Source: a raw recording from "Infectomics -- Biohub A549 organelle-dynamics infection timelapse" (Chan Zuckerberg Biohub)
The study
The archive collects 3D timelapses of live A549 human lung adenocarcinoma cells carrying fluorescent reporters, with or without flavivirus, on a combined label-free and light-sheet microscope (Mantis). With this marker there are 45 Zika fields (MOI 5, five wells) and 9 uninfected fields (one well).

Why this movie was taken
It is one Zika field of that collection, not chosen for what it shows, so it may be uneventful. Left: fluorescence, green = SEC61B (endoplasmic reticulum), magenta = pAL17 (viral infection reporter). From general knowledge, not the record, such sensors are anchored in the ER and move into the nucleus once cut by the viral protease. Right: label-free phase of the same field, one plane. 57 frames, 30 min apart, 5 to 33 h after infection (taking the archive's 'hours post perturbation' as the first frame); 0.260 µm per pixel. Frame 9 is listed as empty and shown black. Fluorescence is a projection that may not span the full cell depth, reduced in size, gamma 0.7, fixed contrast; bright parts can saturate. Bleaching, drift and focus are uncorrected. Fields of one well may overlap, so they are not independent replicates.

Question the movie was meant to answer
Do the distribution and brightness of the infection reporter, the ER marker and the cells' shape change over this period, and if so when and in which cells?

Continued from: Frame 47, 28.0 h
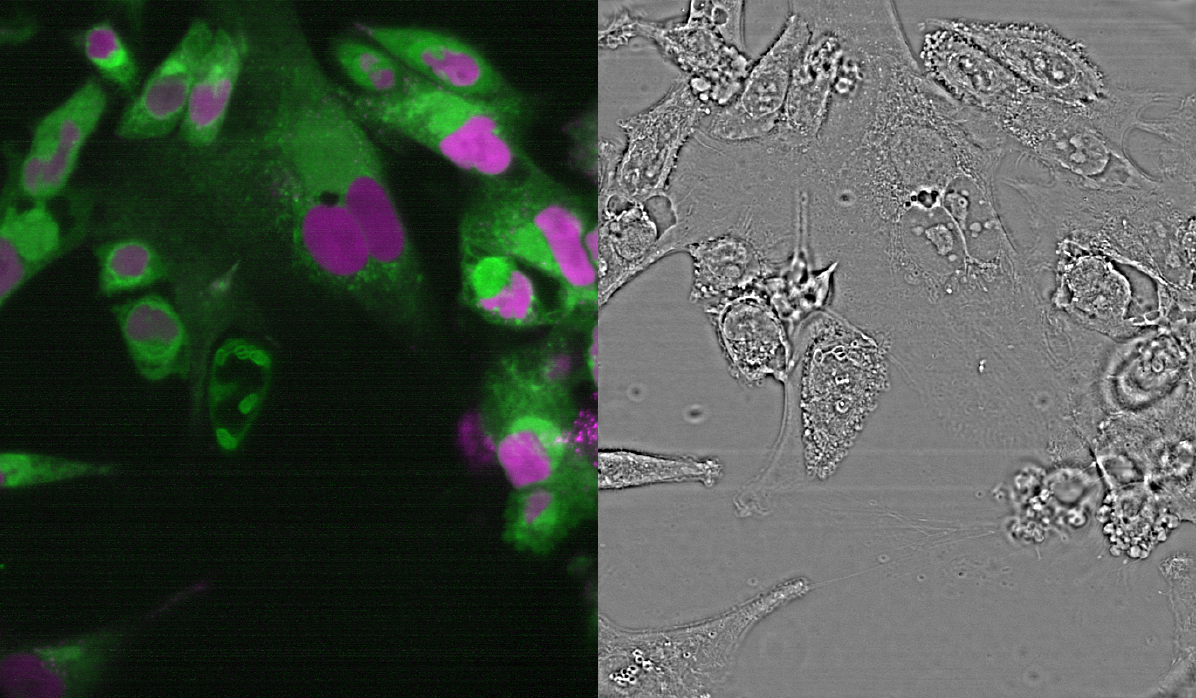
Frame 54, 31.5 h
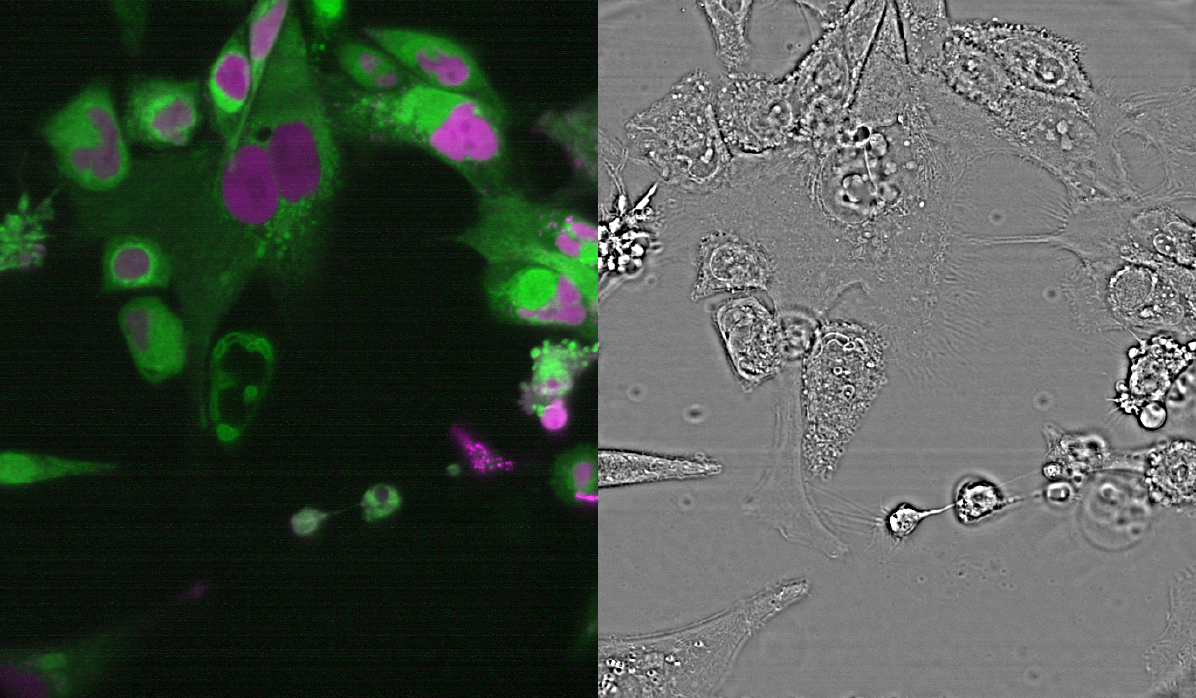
Two more cells with dense ER masses and nuclear pAL17 break apart, most likely by apoptosis, and both have been in view for many hours. The cell at the lower right edge is the former lower-left spindle cell, which migrated across the field. It keeps a smooth pAL17-positive nucleus under its ER cap until 30 h, then by 30.5 h has burst into blebs; SEC61B beads and round pAL17-bearing bodies follow. The left-edge cell, the upper-left cell of the early notes whose ER mass kept re-forming, likewise becomes a bleb cluster between 30 and 30.5 h. Their nuclear pAL17 first exceeded the cytoplasm at about 9.5 to 11.5 h, so death is abrupt but comes some 19 to 21 h after release. That fits accumulated viral stress, but the upper right-edge daughter survives with its sharply bounded mass, so ER masses do not set the timing.

The shrivelled remnant beside the binucleate cell rounds up and moves over its lower nucleus by 31 h, looking less refractile by 31.5 h. The living cell may be dragging or engulfing it; the intact nuclear pAL17 beneath suggests it lies above the nucleus. The binucleate cell's ER patch spreads out again, weakening the viral-remodelling reading there, while nuclear pAL17 persists. The middle SEC61B-bright cell still stays attached.

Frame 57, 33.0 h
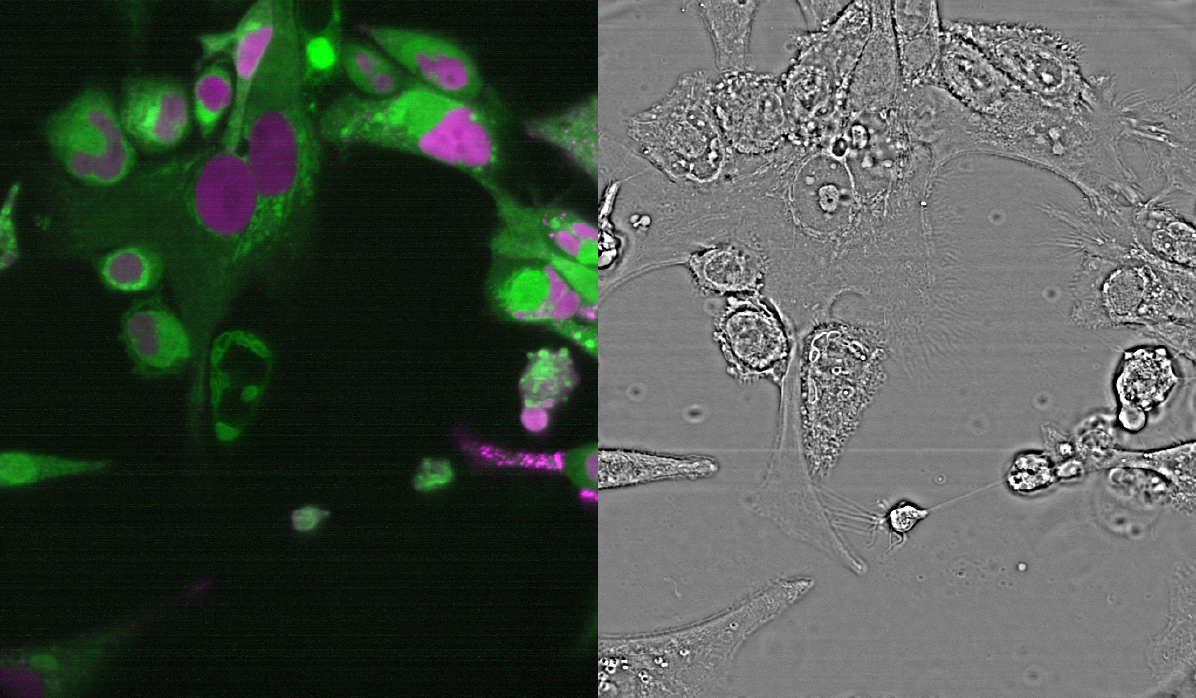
The living cells largely hold their late state, while dead ones compact. The former spindle cell's blebs draw into a rounder cluster by 32 h with a pAL17-bearing body still attached, fitting late apoptosis. A remnant of the lower group loses its thick link to another fragment and shifts toward the right-hand debris, probably pulled by tension.

The binucleate cell keeps pAL17 in both smooth nuclei, still about five times its cytoplasm, though roughly half as bright as at 23 h; bleaching or reduced synthesis could explain the fading. The remnant that reached its lower nucleus loses its refractile outline by 32 h, and a nucleolus is clear by 32.5 h, so it may have been engulfed or washed away; small round bodies beside the nuclei could be the cell's own vacuoles. The upper right-edge daughter survives with its ER mass against a bent nucleus. A SEC61B-poor process stretches, its pAL17 puncta spreading along it. A similar punctate sheet was already present beside the contracted ball at 26.5 h, so it is probably another cell and does not overturn the death reading.

Overall, nuclear pAL17 strengthens asynchronously from about 8.5 h and deaths of labelled cells follow from 23 h. Uninfected fields of the collection show neither the nuclear shift nor the same loss of cells, so infection is the likely cause, though the uninfected fields share one well.

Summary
Zika builds its proteins on the ER, marked here by SEC61B. pAL17 presumably leaves that membrane for the nucleus once the viral protease cuts it. At 5 h most cells are spread, with pAL17 in cytoplasm and puncta and nuclei dimmer, as in uninfected cells. Between 8.5 and 10.5 h nuclear pAL17 overtakes the cytoplasm in the binucleate cell, the upper-left cell and its neighbour; the lower-left spindle cell follows by 11.5 h and others later. The binucleate nuclei are partly hidden under ER at 11 h and at 14.5–16 h, but hold the sensor to 33 h. Compact ER masses form beside many nuclei; early ones disperse as cells change shape, but from about 17.5 h several become persistent and sharply bounded. Cells still divide, mainly between 16 and 25 h, and pAL17 returns to daughter nuclei. Probable apoptosis of labelled cells begins at 23 h and recurs until 30.5 h, breaking cells apart within about an hour. The spindle and upper-left cells die some 19–21 h after release, while the binucleate cell survives, so sensor release does not predict prompt death.

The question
Yes, all three features change. Nuclear pAL17 rises over its surroundings in most sensor-positive cells, starting at 8.5–11.5 h in the earliest (compare 8, 10.5, 13 and 19 h). SEC61B shifts from meshwork toward compact masses, clearest from 17.5 h and in the right-edge daughters at 24 h. Shape changes begin as migration, then include mitotic rounding and, from 23 h, blebbing and fragmentation. In two other Zika wells nuclei also begin to overtake the cytoplasm at 9.5–11 h. In three uninfected fields nuclei stay dimmer than the cytoplasm to 33 h, compact ER masses are rare, and cells fill the field instead of thinning out. That ties the changes to infection, and one-sided ER and replication clusters are known in Zika-infected A549 cells (PMC13288479). Limits remain: the uninfected fields share one well and may overlap, no viral stain shows which cells are infected, some cells lack detectable sensor, and cells enter and leave. Absolute brightness is also affected by thickness, ER overlap, saturation and bleaching.

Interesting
1. Nuclear pAL17 spills out at mitosis and returns within roughly 0.5–1 h of daughter separation (right-edge cell, 19–20 h; left-hand pair, 24–25 h). In the pAL17-rich cell it spills at 20–21 h while the cell stays spread, about 3 h before it contracts, which looks like nuclear rupture before death. I am sure of the redistribution, fairly sure of cleavage, less of rupture. Test: a protease-dead sensor, a protease inhibitor and chromatin and lamin markers.

2. ER masses are lost from view in mitosis and reappear in daughters within 0.5–1 h (right-edge cell, 19.5–20 h; upper spindle cell, 21.5–22.5 h). They may be replication compartments that disassemble and re-form, or bodies that leave the imaged depth. Their rarity in uninfected cells argues against SEC61B-induced whorls; their identity is unproven. Test: dsRNA and NS3 staining, full-depth imaging and correlative electron microscopy.

3. The middle SEC61B-bright cell thins its ER to a rim with ring-like bodies yet stays attached to 33 h. This could be slow degeneration, ER-phagy or overexpression stress; the change is clear, its cause unknown. Test: viability and autophagy reporters, a second ER marker and viral staining.

